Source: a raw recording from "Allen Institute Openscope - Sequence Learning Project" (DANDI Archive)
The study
Head-fixed mice on a running wheel passively watch three 2 s greyscale natural movie clips (A, B, C) while two-photon imaging covers four visual cortical areas at two depths each. Random-order sessions come before and after training sessions that repeat A-B-C. It asks whether cortical neurons come to predict a learned sequence, and whether this is common to several areas.

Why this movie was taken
It is one of many recordings, not selected for what it shows. It is from a training session (no earlier one on record), repeats 351-361 of 500, about 35 min in. Awake female mouse 688426, 145 days old, Cux2-CreERT2;Camk2a-tTA;Ai93(TITL-GCaMP6f); lateromedial visual cortex (LM), 269 µm deep. GCaMP6f in upper-layer excitatory neurons brightens when a cell fires. Left: fluorescence, fixed contrast. Right: same field as dF/F against each pixel's clip median, 0% (black) to +64% (white); flickering speckle is noise. 142 frames, 0-59.32 s, about 0.42 s apart, each averaging 4 raw frames; smoothed, motion-corrected by the authors; 1.21 µm per pixel. Clips run back to back: A starts at -1.2 s, B 0.8, C 2.8, A 4.8, then every 6 s. Recorded running: about 3-18 s and 42-51 s; otherwise 0 cm/s in 3 s means.

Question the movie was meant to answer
Which cells change in brightness, when, and is there any relation to the clips or to running?

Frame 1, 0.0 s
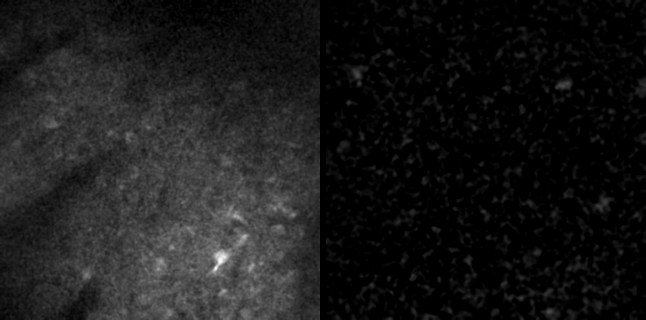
Excitatory pyramidal neurons in the upper layers of LM, a higher visual area, sit here within a dense mesh of their own dendrites and axons. LM receives strong input from primary visual cortex, along with thalamic input and feedback, and local inhibition normally keeps firing in these layers sparse. When a cell spikes, calcium enters through voltage-gated channels and GCaMP6f brightens within tens to hundreds of milliseconds. In other cortical neurons it then loses half its signal in roughly 0.1-0.4 s (PMC4177405), so each 0.42 s frame blurs single spikes into bursts and a brief burst can fade within one or two frames. After about 350 repeats of A-B-C, a cell could follow an image feature, anticipate the next clip, follow running or arousal, or fire without relation to any of these.

At this moment clip A has been on for 1.2 s, the mouse is still, and the population is mostly quiet. Only a few soma-sized patches rise faintly above their medians, perhaps weak or decaying transients. The brightest neuron, with processes extending from its soma, hardly stands out in dF/F, so its brightness is probably a high resting signal (strong expression or raised calcium) rather than a burst now. The diffuse glow is mainly labelled neuropil, and the dark oblique bands are probably shadows of overlying blood vessels.

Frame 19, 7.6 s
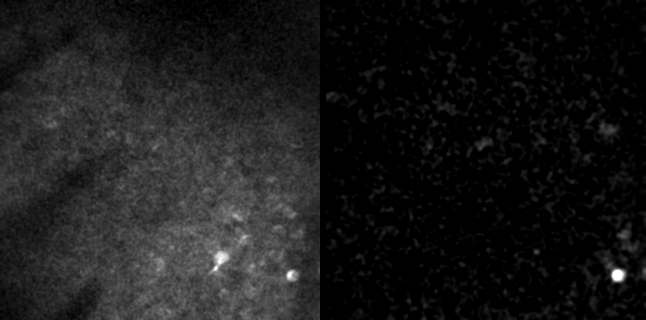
One upper-layer neuron fires in two bursts while the rest of the imaged population stays sparse. This cell is near its median at 5.0 s, but by 6.3 s, 1.5 s into clip A, its soma is about 90% brighter. At 6.7 s it has fallen to about 20%, and at 7.2 s, 0.4 s into clip B, it is up by about 140% and still off scale at 7.6 s. So it paused between A and B and then fired again more strongly; one slow transient cannot explain it. It appears as a ring around a darker centre, as expected when GCaMP6f fills the cytoplasm but is largely excluded from the nucleus.

At nearly the same phases of the previous cycle this cell was quiet, which argues against a reliable response to A or B. Running began in between and may have raised its gain, but nothing brightened widely at 3.8 or 5.0 s, so running did not simply excite everyone. A mid-field cell fired briefly at 1.7 s, in B at rest, so running was not required for activity either.

The persistently bright neuron rises slightly at 6.3 s, in soma and dendrites together, and settles by 7.6 s. It may also fire, though the focal plane drifts a little between 5 and 7 s as the mouse speeds up.

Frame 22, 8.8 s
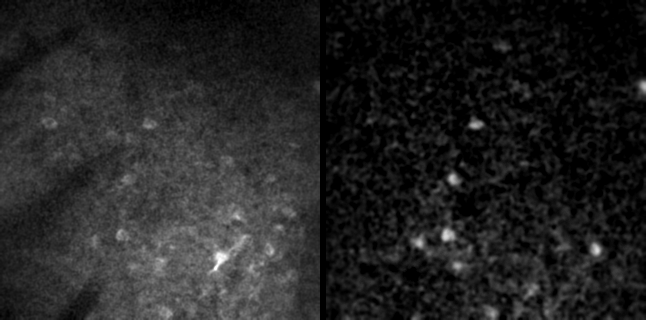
A scattered set of upper-layer neurons fires almost together as clip B gives way to C. The field is nearly quiet at 8.0 and 8.4 s, then at least seven separate somata brighten in the single step to 8.8 s, several as rings, and the neuropil around the lower cells rises by about 4% in the same step. C starts at about 8.8 s, so feedforward drive from the abrupt scene change is a likely cause. Late-B content, anticipation of C and running-related gain remain possible, and frames this coarse cannot order them. The outlines of silent cells do not change at this step, so tissue movement is a poor explanation. The bright neuron's processes gain a little signal too, so it probably joins weakly. Recurrence at the next C onset, near 14.8 s, would favour a clip-locked response.

The earlier bursting cell drops from off scale to about 40% by 8.0 s and is nearly gone by 8.8 s. This favours spiking that lasted until about 7.6 s, followed by ordinary calcium clearance.

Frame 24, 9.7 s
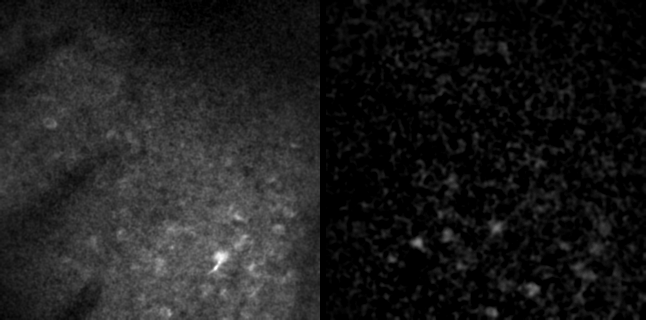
The upper-layer response evolves through early clip C, with neurons joining and dropping out at different times, then largely ends. By 9.3 s, about 0.5 s into C, one upper soma active at 8.8 s has already faded. Meanwhile a lower cell climbs off the dF/F scale and several more join, one of them strongly. By 9.7 s most are faint or gone, while a few weak somata remain. This stagger suggests a brief, changing subset of active cells, perhaps following successive image features, with local inhibition probably helping to end it.

The strongest cell falls from about 97% to 21% in one frame, and the persistently bright neuron's dendrites lose more than half of their small rise. That implies a half-decay near 0.2 s, within the range reported for GCaMP6f elsewhere (PMC4177405), so spiking seems to have stopped almost together across the group at about 9.3 s. Silent cells keep their outlines through these frames, so movement is not needed to explain the collapse. Clip locking remains untested until C returns.

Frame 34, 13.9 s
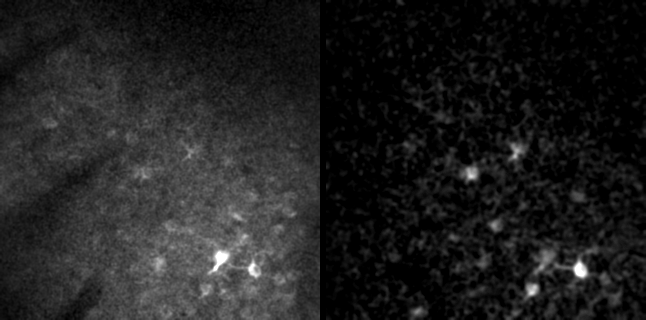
Firing passes from single upper-layer neurons during clip A to a small group during B. The field is almost silent at 10.9 s, just after A begins, so neither a scene change nor running is enough by itself to recruit many cells. One soma beside the vessel shadow is active at 11.8 s and quiet by 12.6 s.

At 12.6 s, late in A, the persistently bright neuron fires strongly and its dendrites light up along much of their visible length. Spikes back-propagating from the soma are the likely cause, though dendritic spikes could add calcium. By 13.0 s the dendrites fade while the soma stays bright, as expected because thin processes clear calcium faster. This cell also rose late in the previous A, a weak hint of clip locking.

By 13.9 s, 1.1 s into B, it is dimming as a neighbour goes off scale and several other somata brighten. Their processes lie close, but that does not show a synapse. The field was nearly quiet at this phase of the last B, which argues against a reliable group response.

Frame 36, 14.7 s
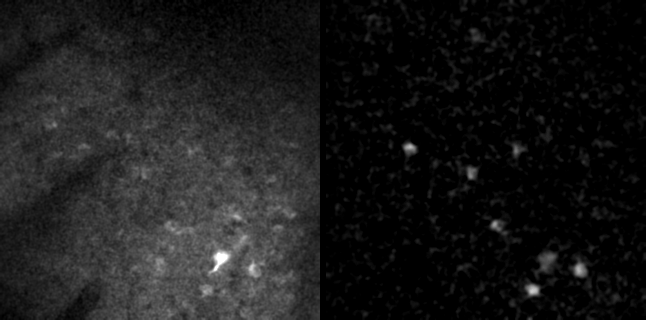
The small group recruited during clip B is winding down, with firing ending at different times in different neurons. At 14.3 s, one more upper-layer cell, to the left of the group, starts firing. A mid-field soma and one below the persistently bright neuron strengthen, while a soma at the lower edge has already faded. The brightest neighbour loses signal in its thin process first and its soma drops well below the ceiling only by 14.7 s, again as expected if processes clear calcium faster. Most other active somata dim by then without vanishing, more slowly than the group at 9.7 s, so spiking here probably tapers off rather than stopping all at once.

The last 0.4 s of the previous B was nearly quiet, so this late-B activity does not simply repeat, and it gives little support to reliable anticipation of C. No new group appears at 14.7 s, but this frame falls right at C onset, too close to rule out a response to it.

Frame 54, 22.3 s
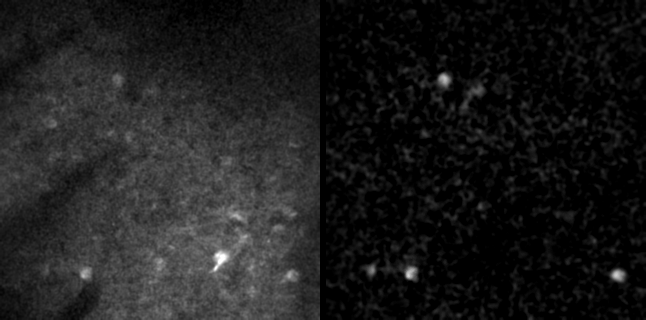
Firing in the upper layers of LM returns to sparse, separate bursts in a changing set of neurons. The clip-B group fades by 16.0 s, but its strongest member rises again at 15.1-15.6 s, early in C. One upper cell is active at 17.2 s. By 17.7 s, 0.9 s into A, a cell left of the lower vessel shadow switches on; it stays high until about 20.6 s and is faint by 22.3 s, so it probably spiked repeatedly through A and B. A cell at the field's edge joins it at 18.5 s. A different neuron, right at the tip of that vessel shadow and about 50 µm away, then starts at 20.6 s, late in B, and is still active at 22.3 s. The cell that burst at 6.3-7.6 s fires again at 21.5-21.9 s, this time in C and at rest, so neither one clip nor running explains it.

Running ends at about 18 s and the focal plane drifts slightly between 17 and 20 s, which could favour some cells over others, but their separate onsets show real firing. The persistently bright neuron shows no rise at 18.5 s, late in A, and the B group does not return at 19.8 s. Nor does a large group appear at 21.0 s, just after C onset. This weakens reliable clip locking, although stopping running may have lowered visual gain.

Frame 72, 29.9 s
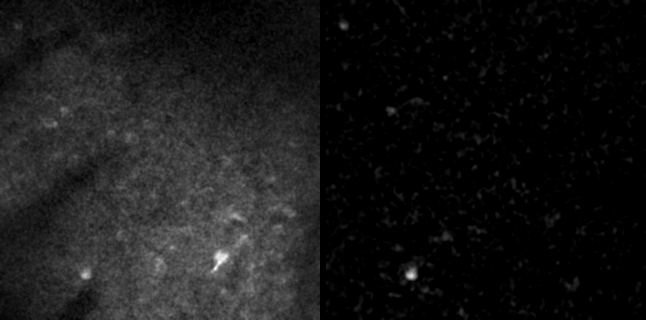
The neuron at the lower vessel shadow strengthens its firing while the upper layers around it stay sparse. Its soma climbs to about 95% at 22.7 s, as A begins, dips, and is far off scale at 24.8 s, the A-B boundary. Short thin segments light up nearby at the same moment, probably its dendrites crossing the imaging plane and carrying calcium from back-propagating spikes, though fibres of an unseen cell are possible. By 26.1 s the segments are gone but the soma stays saturated, then it dims gradually to 29.9 s. That tail is long for GCaMP6f after a single burst, so spiking probably continued at a falling rate.

Its activity now spans 20.6 to 29.9 s, about one and a half A-B-C cycles without running, so locomotion does not explain it; clip drive or a persistent internal or network drive are both possible.

Other somata brighten briefly and separately. The group seen just after C onset at 9.3 s is absent at 27.3 s, and the persistently bright neuron shows no clear rise at the end of A, further weakening reliable clip locking.

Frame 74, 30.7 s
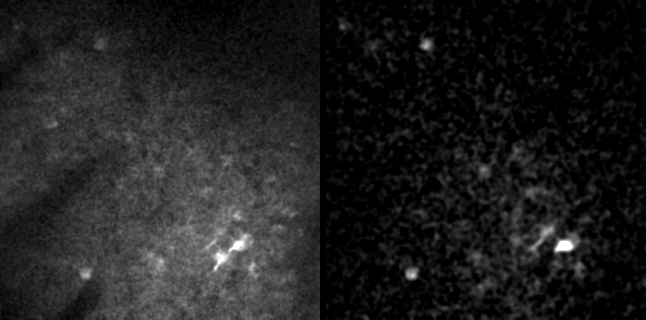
A neuron immediately beside the persistently bright cell begins a burst as clip A ends, with the mouse still. Its soma is near its median at 29.9 s, rises by about 20% at 30.3 s and exceeds the dF/F scale at 30.7 s. This build-up over two frames suggests calcium accumulating from repeated spikes. A thin process next to it appears only at 30.7 s; it may be this cell's dendrite or another neuron's, so I cannot assign it. The surrounding neuropil rises by about 5% in the same step, which suggests broader local input, since resting outlines of silent cells elsewhere hold steady in this frame.

A separate upper cell switches on by 30.3 s, while the neuron at the lower vessel shadow stays at a reduced level. The persistently bright soma shows no clear rise, so its late-A activity at 6.3 and 12.6 s again fails to recur. Both earlier events came during running, so locomotion may have contributed.

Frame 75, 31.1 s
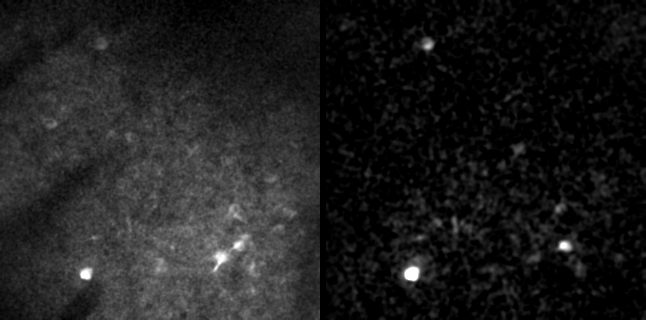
The neuron at the lower vessel shadow fires a new burst about 0.3 s into clip B, going from about 40% at 30.7 s to well off scale at 31.1 s. Faint thin segments appear nearby, as they did during its burst at 24.8 s, which strengthens the idea that they are its dendrites carrying calcium from back-propagating spikes. It was also off scale around the previous A-B change, so late A or B onset may boost ongoing activity while the mouse is still, though two cycles cannot exclude chance, and it was quiet at the A-B change before those.

The cell beside the persistently bright neuron drops but stays active, and the adjacent process fades below detection, as thin dendrites can within one frame. The surrounding neuropil falls only by about half, so the local input proposed at 30.7 s was probably real and is waning. The upper cell keeps firing or decays slowly, now as a clearer ring.

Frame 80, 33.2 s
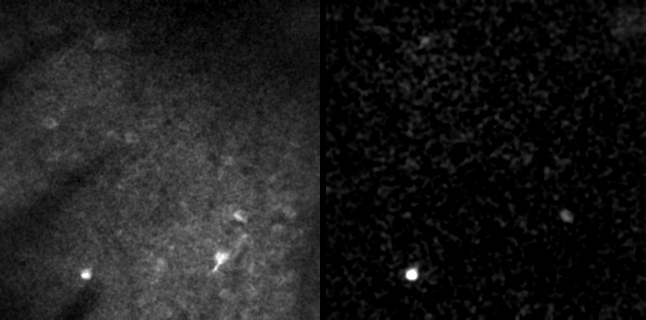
A few neighbouring upper-layer neurons join in during clip B, then fall quiet before C, with the mouse still. By 31.6 s, 0.8 s into B, one soma above the persistently bright neuron and another below it strengthen, while the cell beside it is already fading. Most are faint by 32.4 s, and the separate upper cell has faded too. This loosely resembles the larger B group at 13.9 s, so running is not required for activity here, but B cycles without a group argue against reliable drive.

As the soma above fades, signal appears about one cell width away and remains weakly active at 33.2 s. The surrounding outlines do not shift in these frames, so a close neighbour probably started firing.

The neuron at the lower vessel shadow peaks around 31.6 s, then declines slowly but stays off scale; its nearby thin segments vanish by 32.0 s, consistent with faster dendritic clearance. No group has appeared 0.4 s into C, again weakening an onset response.

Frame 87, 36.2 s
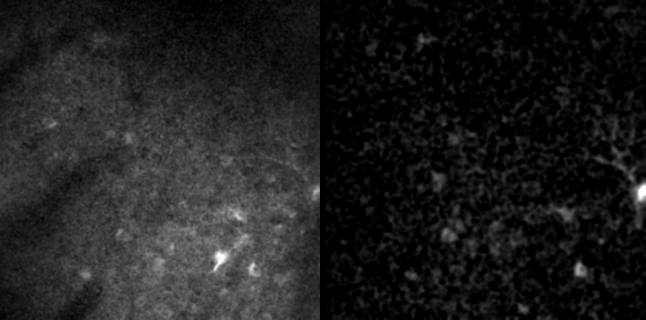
A neuron at the field's right edge fires a strong burst about 1.4 s into clip A, with the mouse still. It is not evident at 35.8 s; by 36.2 s its soma is off scale and branching dendrites carry calcium well into the field, probably from back-propagating spikes. The plane is steady here, so the joint rise of soma and branches is a genuine burst.

Smaller, staggered activity precedes it. The cell above the persistently bright neuron fades while weak somata appear by 34.5 s, still late in C. At 34.9 s, just as A begins, a soma beside the bright neuron is already strong and others around it are up, one of them below it. The first fades from 35.3 s, while the one below climbs to a peak at 35.8 s and lasts. Activity that is strong this close to onset probably began before A, so A onset can account for only part of it.

The neuron at the lower vessel shadow drops to faint by 35.3 s and has nearly faded by 36.2 s, so its sustained firing has paused or ended. The coming A-B change will test its boundary-related bursts.

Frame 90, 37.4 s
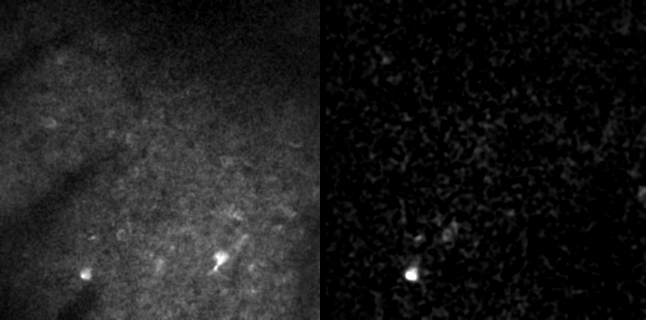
The neuron at the lower vessel shadow bursts again early in clip B, going from faint at 37.0 s to off scale at 37.4 s, with the mouse still, so it had only paused. It has now been strongly active around three successive A-B changes, which favours late-A or early-B drive. Its quiet before about 20 s suggests that this response depends on state, perhaps emerging after running stopped. The bursts have come about 0, 0.3 and 0.6 s into B, steadily later, so an internal rhythm slightly slower than the 6 s cycle fits at least as well.

The right-edge neuron's dendrites fade before its soma, which is faint by 37.4 s, as expected if firing stopped and processes cleared calcium faster. An upper cell and its thin process stand out briefly at 36.6 s. Several other somata drop together by 37.0 s, as A gives way to B, and one near the lower burster returns as a fainter ring by 37.4 s. Silent cells keep their outlines, so this is probably a real pause in firing.

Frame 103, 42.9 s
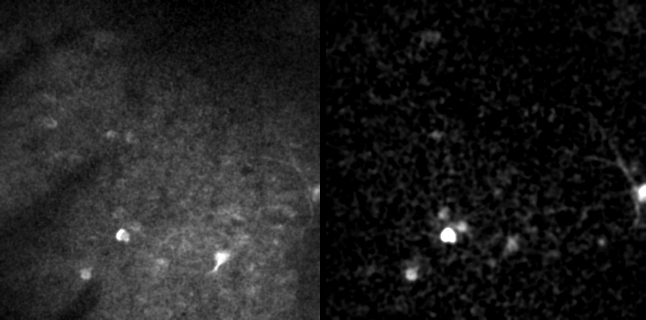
Upper-layer firing jumps from scattered cells to several strong bursts as clip A gives way to B and running resumes. One soma by the upper vessel shadow fires its strongest burst at 41.7 s, about 0.9 s into A and before running is recorded, then decays steadily to faint by 42.9 s. At 42.9 s the right-edge neuron and the cell seen as a ring beside the lower burster go off scale and several weaker neighbours brighten. The right-edge cell's dendrites light up again, as at 36.2 s. That makes two consecutive late-A bursts, one at rest and one near running onset, but the second comes later in A, so clip drive is only suggested. Neuropil rises by about 2-3% at the same step, consistent with arousal or shared input, and silent cells have not yet shifted.

Earlier, several distant somata are active at 39.1 s, 0.3 s into C, but most had begun by 38.7 s, as C started, and one by 38.3 s, so this is weak support for a C-onset response at rest. A cell beside the persistently bright neuron is then active alone through 40.0-41.2 s.

The lower burster rebounds at 38.7 s, then stays moderately active without clear renewal yet at this A-B change.

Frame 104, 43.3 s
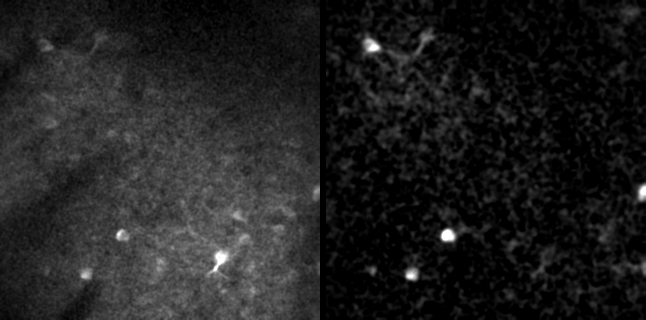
Another neuron in the upper layers joins the sparse activity about 0.5 s into clip B, as running continues. Its soma, high in the field, is not evident at 42.9 s and reaches the top of the dF/F scale at 43.3 s, most likely a burst of spikes. A thin, V-shaped process and patchy nearby neuropil brighten with it. One arm leads toward the new soma and the other toward a neighbouring patch, so the process could be dendrites of either cell.

The right-edge neuron's dendrites fade while its soma stays off scale, again consistent with faster dendritic clearance. The ring-shaped cell stays strongly active though past its peak, and the lower burster strengthens modestly, weak further support for early-B drive.

Several weaker somata fade in one step, as brief transients can. The persistently bright neuron now shows a forked process, and calcium rises slightly along its dendrites and lower process together, so it is probably starting to fire.

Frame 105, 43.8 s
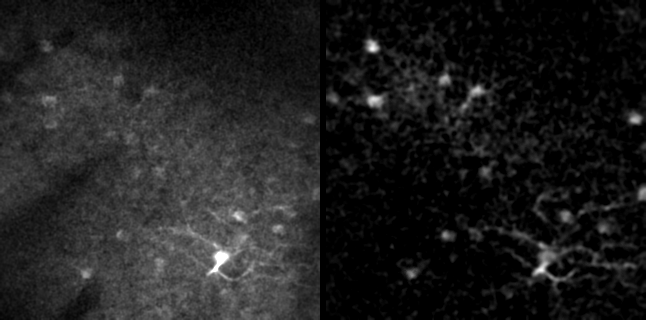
The persistently bright neuron fires a burst about 1.0 s into clip B, as running continues. Calcium rises by nearly 30% in its soma, about 45% in its lower process and about 20% along dendrites on several sides, some reaching far from the cell body. The same branches lit up to a similar extent at 12.6 s, consistent with back-propagating spikes. This time the burst comes in B rather than late A, which weakens its clip locking further. Its clear events have all come during running, so locomotor or arousal gain is a better candidate.

The ring-shaped cell falls from about 105% to 33% in one step and the lower burster also dims, while the V-shaped process vanishes. The ring fell as fast after its burst at 9.3 s, so ordinary clearance can explain it. The focal plane does begin a small shift here, which may add to the change in weaker cells, but the somatic and dendritic pattern of the bright neuron is too specific to be produced by it.

Several separate upper-field somata also brighten, at nearly the B phase of the 13.9 s group, also during running. State-dependent B drive is possible, though two such groups among ten cycles could be chance.

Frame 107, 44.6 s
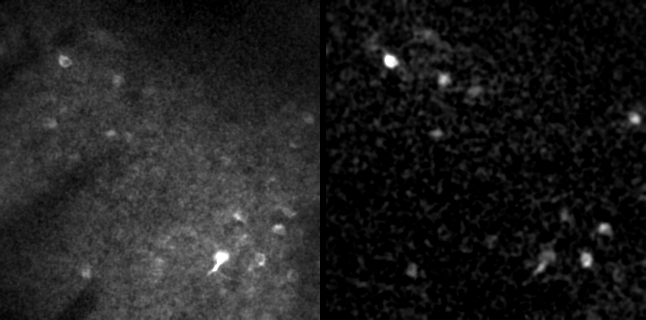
Firing passes between upper-layer neurons in late clip B as running continues, with no joint burst. Two somata high in the field that were bright at 43.8 s fade by 44.2 s, while a nearby cell strengthens and then weakens by 44.6 s, and its neighbour dims steadily. This staggering suggests that at least some of the recruitment at 43.8 s was real spiking.

By 44.6 s a ring-shaped soma between the fading upper cells and the vessel shadow goes off scale, and another ring appears just beside the persistently bright neuron. Both probably fire bursts, about 0.2 s before C. Anticipation of C is possible, but late-B activity has varied too much between cycles to support it, and late-B image content or running-related gain would serve as well.

The persistently bright neuron loses half of its dendritic signal by 44.2 s while its soma stays raised. The tissue remains in its shifted position rather than moving back, so this is best read as faster dendritic clearance after a burst.

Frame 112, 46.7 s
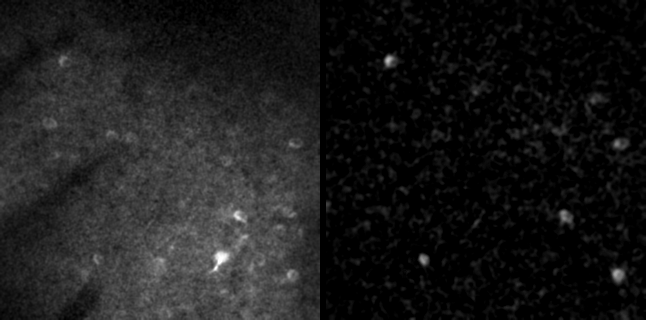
Firing thins out through clip C while the mouse runs, then a different small set of neurons becomes active as C ends. At 45.0 s, 0.2 s into C, the persistently bright neuron's dendrites rise again with its soma, a second, smaller burst, and it settles by 46.3 s. The cell beside it peaks in the same frame, having begun before C, and is nearly gone by 45.9 s. No group appears about 0.5 s into C, although the mouse is running as it was at 9.3 s, so a resting state cannot explain the missing onset response here.

The upper ring-shaped cell dips to about 20% at 45.4 s, rises again and is off scale at 46.3 s, a second burst about 1.7 s after the first. The plane is steady across the dip, so the cell probably paused and fired again. A cell at the field's upper edge is briefly active at 45.4-45.9 s.

A soma beside the lower burster appears at 46.3 s. By 46.7 s, one above the persistently bright neuron and two farther right stand out, one of them the cell that burst at 6.3-7.6 s. Late-C content, anticipation of A or running could recruit them.

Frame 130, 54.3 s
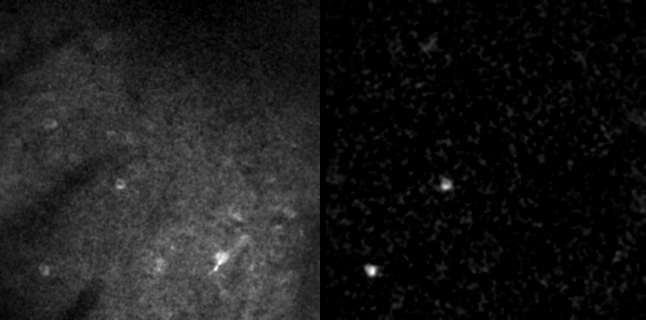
The upper layers of LM pass from a few bursts to near silence, then two separate neurons fire. At 47.5-48.0 s, early to mid A, one of the two cells farther right goes off scale and the soma above the persistently bright neuron stays active. Both were weakly active before A, but the strong burst came 0.7 s into it, so A content may have added to firing already under way. By 49.2 s nearly everything is at baseline, soon enough for ordinary GCaMP6f decay if spiking stopped.

The quiet begins as running slows (8 cm/s on average from 48 s) and lasts through B, C and the next A onset, with only a faint cell at 51.7 s. Sparse firing therefore appears in both running and rest. The lower burster is not evident at 49.2 s, which weakens the A-B drive I had favoured.

By 54.3 s, late in A at rest, a mid-field soma by the vessel shadow and one left of the lower shadow are bright rings, silent at 53.0 s. The latter is not the burster, whose soma stays dark, but the cell that fired from 17.7 to about 20.6 s. Both of its strong bouts began about 1 s into A, but it skipped most other As. The persistently bright neuron does not rise.

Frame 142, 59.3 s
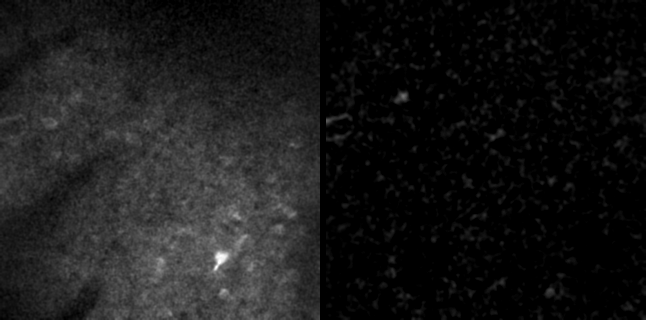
Sparse firing passes between separate upper-layer neurons as the mouse rests. The two late-A somata fade by 55.1 s, 0.3 s into B, and the lower burster stays silent across this boundary, so the A-B drive I favoured fails again. A soma left of the persistently bright neuron and another near the right edge are active instead; only the first remains at 56.0 s, while another cell above the lower vessel shadow fires briefly at 55.5 s.

At 56.4 s, late in B, the soma below the persistently bright neuron is already up by about 66%, before C begins, and it peaks at 56.8 s. It also fired as the earlier B ended at 38.7 s, but not in the other cycles. Its faint tail to about 59.3 s suggests some continued firing. Thin, paired processes at the left edge and a weak upper soma appear early in A; no visible cell body identifies the processes' owner.

Over about ten cycles, no cell seen here followed a clip reliably. Activity occurred in both running and rest; the larger groups mostly came during running, but two bouts of running are too few to establish the link.

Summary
Excitatory neurons in upper LM combine visual, recurrent, feedback and state-related input, while inhibition normally keeps their firing sparse. Spikes admit calcium and brighten GCaMP6f, so this movie shows bursts better than single spikes. Activity passed between small, changing sets of cells. One neuron burst at 6.3 s, paused, and burst again at 7.2-7.6 s; at least seven brightened around C onset at 8.8 s, and another group fired during B at 13.9 s, all during running. A cell left of the lower vessel shadow fired from 17.7 to about 20.6 s. At rest, a different neuron at the tip of that shadow, about 50 µm away, started at 20.6 s and burst repeatedly, notably at 24.8, 31.1 and 37.4 s, with smaller sets around it. Strong bursts returned near running onset at 42.9-43.8 s, but the field was nearly silent by 49.2 s, as running slowed. Separate cells then fired at rest to the end. Some dendrites lit up with somata, probably through back-propagating spikes. The focal plane drifted slightly around 5-7, 17-20 and 43.3-44.2 s and stayed shifted for many seconds, but no abrupt one-frame shift was detected at the group bursts and collapses, which therefore look like real calcium changes.

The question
The movie answers partly. It shows which cells changed and when, but none of 14 traced cells followed the clips reliably over about ten cycles, nor did the same cells in this mouse's next-day session. The C-onset group at 8.8-9.3 s did not return as a group at 21.0, 27.3 or 33.2 s, or in C during running at 45.4 s. The lower burster was active around three A-B changes (24.8, 31.1, 37.4 s), each time a little later in phase, and not reliably before or after. Running was neither necessary (30.7, 36.2 s) nor sufficient (10.9, 16.4 s) for activity. The largest groups fell in running, but average activity, about 4.7 active spots per frame against 3.5 at rest, was not distinguishable from chance with only two bouts. Elsewhere LM contains cells tuned both positively and negatively to running (PMC8967903). This movie alone cannot separate anticipation from image response, nor show learning.

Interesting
1. The lower burster stayed intermittently active from 20.6 to about 44 s, mostly at rest. In the next day's session, with the mouse still throughout, it burst again and again at many different clip phases. That favours an internal or network rhythm near the 6 s cycle over late-A or early-B input. A state gate is also possible, although the small focal drift at 17-20 and 43.3-44.2 s overlaps its active period. Sustained firing is fairly likely; its cause is uncertain. Test it by jittering clip order and intervals, with pupil and running recorded.

2. The persistently bright neuron burst at 12.2-12.6 and 43.8 s, with calcium along the same dendrites to a similar extent, and a smaller burst at 45.0 s. These clear events came during running, but in two other sessions of this mouse it showed none at rest in one and no burst in the running bouts of the other, so running alone does not drive it. It was about as bright in all three sessions over five days, without a visible dark nucleus, which favours strong expression over a passing calcium rise; such filling can mark stressed cells in other GCaMP work (PMC4177405). A calcium-insensitive co-label and targeted recording would test this.

3. Dendritic signals often faded before somata (13.0, 14.7, 26.1, 37.4, 44.2 s). At 13.0 s the dendrites lost more than half their signal while the soma lost a quarter, in a stable plane, so thin processes probably do clear calcium faster. Faster imaging of soma and dendrites together, with recorded spikes, would confirm this and detect local dendritic events.

